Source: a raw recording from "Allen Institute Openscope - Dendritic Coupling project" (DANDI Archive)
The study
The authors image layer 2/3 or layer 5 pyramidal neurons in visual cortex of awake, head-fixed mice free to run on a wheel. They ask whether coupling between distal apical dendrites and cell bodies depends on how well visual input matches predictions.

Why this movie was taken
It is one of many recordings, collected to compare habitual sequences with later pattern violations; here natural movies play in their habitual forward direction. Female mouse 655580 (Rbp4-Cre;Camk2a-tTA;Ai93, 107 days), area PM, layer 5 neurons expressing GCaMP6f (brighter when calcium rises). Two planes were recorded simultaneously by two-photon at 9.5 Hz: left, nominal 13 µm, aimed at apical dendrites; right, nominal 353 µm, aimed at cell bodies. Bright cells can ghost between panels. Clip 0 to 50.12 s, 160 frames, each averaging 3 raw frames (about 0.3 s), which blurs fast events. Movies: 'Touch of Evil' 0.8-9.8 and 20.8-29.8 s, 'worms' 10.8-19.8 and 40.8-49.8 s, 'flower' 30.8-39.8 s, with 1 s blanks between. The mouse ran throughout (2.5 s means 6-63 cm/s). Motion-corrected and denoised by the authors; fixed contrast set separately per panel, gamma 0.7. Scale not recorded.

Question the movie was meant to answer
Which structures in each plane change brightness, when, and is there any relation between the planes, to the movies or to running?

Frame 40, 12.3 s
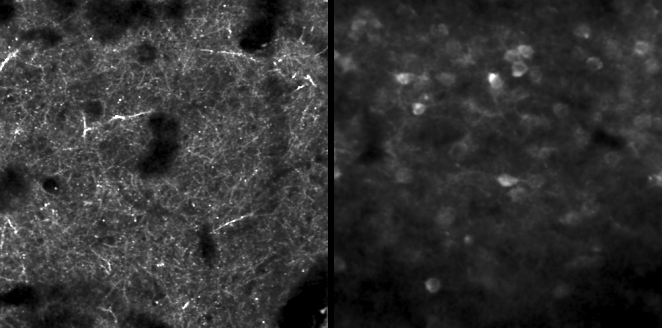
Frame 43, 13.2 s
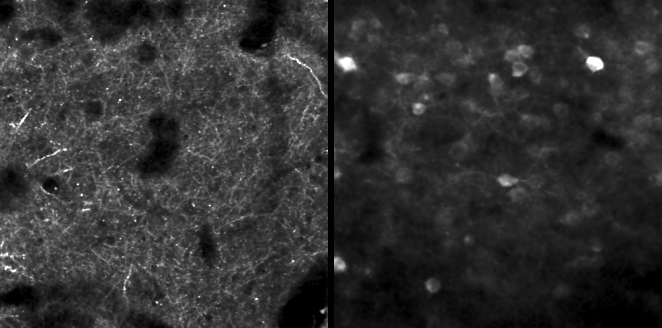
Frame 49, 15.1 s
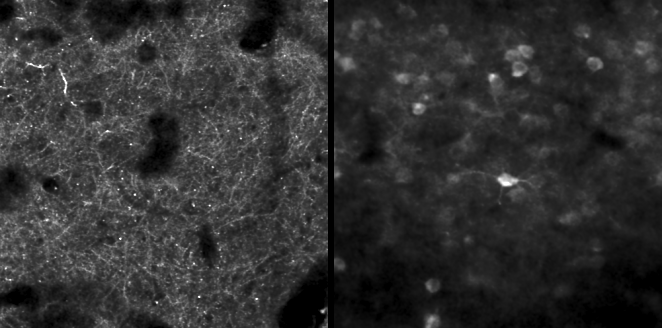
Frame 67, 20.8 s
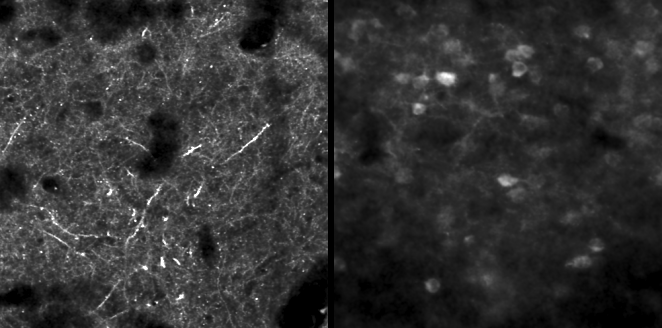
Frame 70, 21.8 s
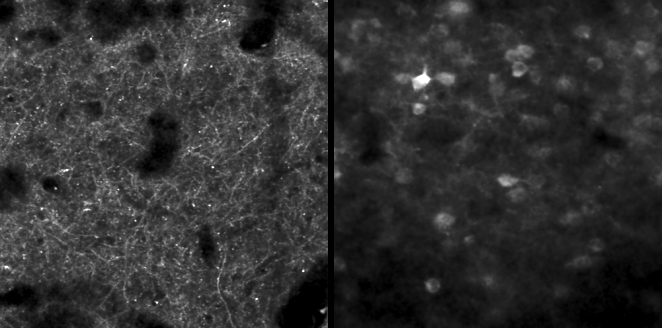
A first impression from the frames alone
Layer 5 firing sequence appears to repeat about 10 s later under a different film. Seen, combining the sheets with the timed notes: much of the order in 'worms' (trial at 10.8 s) returns in 'Touch of Evil' (trial at 20.8 s). The upper-left soma rises in the blank at 10.4 and 20.2 s. The round lower soma is bright at 11.3 and 21.4 s, the ringed upper-right soma saturates at 12.9 and 23.0 s, and a left-edge soma is bright at 13.2 and 23.0 s. The elongated neuron starts at 15.1 and 24.9 s with the same tuft branches. The bright-poled soma follows at 15.4 and 25.5 s, two more at 15.8 and 25.8 s, and the lower pair at 16.4 and 26.5 s. Lags are all near 10 s, the trial period. The films differ, so shared scene content is a poor explanation. Inference: a trained trial clock, a sequence replayed from internal state, or similar running in both trials. The notes treated these as separate coincidences. Caveats: only one pair of trials matches this well, trials 1, 4 and 5 do not show the full order, other cells (star-shaped neuron, angular branches) do not follow it, and I chose the pairing after seeing the data.

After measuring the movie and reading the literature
Repeating cell sequence, probably with mistimed film labels
A chain of deep-layer brain cells really fires in the same order twice, about 10 seconds apart, but the matches start and stop in the middle of the labelled films, so the likeliest (not proven) reason is that one film played twice and this clip's film labels are out of step with the images.

Three tests that would settle the cause could not be run: reading the original timestamps, analysing the full session, and a permutation null for the delay scan. What follows is the best reading without them.

The sequence is real. All seven named cell groups fired in nearly the same order twice, 9.1-10.1 s apart, and the elongated neuron's tuft branches came back with it. Across 77 automatically found cells the two labelled trials correlate at 0.27, above all 1000 shifted controls; in better-placed windows 10 of 12 shared cells agree in time. Averaging three raw frames blurs onsets but cannot create an ordered repeat, and there are no duplicate frames.

What is doubtful is that a different film was playing. Film-driven matches should begin and end with the trials. Here trial 2 resembles trial 1 late and trial 3 early, and trial 3 resembles trial 5 after about 5.5 s. Windows starting about 7 s after printed onset yield two exclusive sequences: A at 8-17 and 18-27 s, B at 28-37 s; none of six A-B pairs match. The next day, in the same registered field, B appears twice, with 11 of 13 and 6 of 10 shared cells in time. The mouse ran on one day and stood still on the other, so locomotion is an unlikely cause. A did not clearly recur in any of five other movies.

Printed labels fail for this mouse: only 2 of 13 same-label pairs match strongly, against 11 of 32 different-label pairs. In another mouse they succeed, 4 of 4 against 0 of 6. Sliding the labels gives a best delay of 26.7-27.0 s, in line with the 7 s phase. That value is weakly supported: it rests on one full same-label pair, day 107 alone prefers +20 s, day 108 alone prefers nothing, and the 7 s phase does not win in day 107 alone. I give 0.80 to some timing error and 0.40 to +27 s.

The excerpt itself may be responsible: films were matched to raw-frame numbers when the clips were made, and an offset there or in the archive file would produce this pattern. Which one is untested.

Cells firing at fixed film times are already reported in V1 and AM-PM. A learned, film-independent sequence would need two programmes crossing trial boundaries; I give it 6%. The useful result is a warning for two clips of this mouse: check stimulus timing, and presumably running speed, against the raw file before tying responses to a film.

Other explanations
1. Film-independent trained clock or replay (the reader's inference), about 6%. For: the lag equals the trial period, and the phase is kept on two days. Against: two exclusive sequences (0 of 6 A-B pairs), and B crosses three printed trial boundaries (T to F, T to T, F to F).
2. Films in the wrong order but onsets correct, about 8%. Explains 2 of 13 against 11 of 32, but not the mid-trial switch.
3. Responses common to all films (onset or blank) as the sole cause, about 3%. Lower cells do fire at about 5.6 s in 4 of 5 day-107 trials, but a common response cannot make two exclusive groups.
4. Running or arousal rhythm, about 2%. B recurs with the mouse running and still (a check and metadata).
5. Chance or selection of the pair, about 1%.
6. Duplicated or spliced frames: excluded; no identical frames, and other cells differ between passes.

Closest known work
Nearest: PMC8397750 (opened). V1 layer 2/3 cells fire in brief episodes at fixed times of a repeated film, stable in time and variable in gain over weeks. Same: sparse, ordered, film-timed events that recur on another day with changed amplitude. Differs: area, layer, verified timing.
PMC10619982 (opened): 97% of AM-PM units are tuned to film segments, and tuning survives immobility. Same: area and independence from running. Differs: spikes, no layer 5 imaging.
PMC8397766 (opened): V1 responses to Touch of Evil drift over days.
PMC10849505 (opened): V1 layer 2/3 activity at omitted, expected stimuli and time-specific rest activity; nearest support for a learned clock, but with short flashed sequences.
PMC10860604 (opened): related consortium study, different stimuli.
PMC6974354 (abstract only): coupled tuft and soma events in layer 5.
Left as new: nothing biological; only the warning about this clip's timing.

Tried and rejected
Running speed against neuropil, motion and event rate as an independent check on timing: ambiguous, slow trends only. Gabor rhythm as a check on its printed 9.8 s onset: activity rises only after about 30 s, but the rhythm measure is no better than its control in the superficial plane. Superficial-plane pixel similarity: fails its negative control (z +20 in the Gabor movie) and gives one wrong-label pair in mouse 647715 (trials 3-4, z 4.1). Reversed matching to day 110: nothing above r 0.18. Mouse 644972 (rec_15984376): 1 of 3 same-label and 1 of 7 different-label pairs at p<0.01, with no delay that fits clearly. First phase scan returned NaN and was rerun.

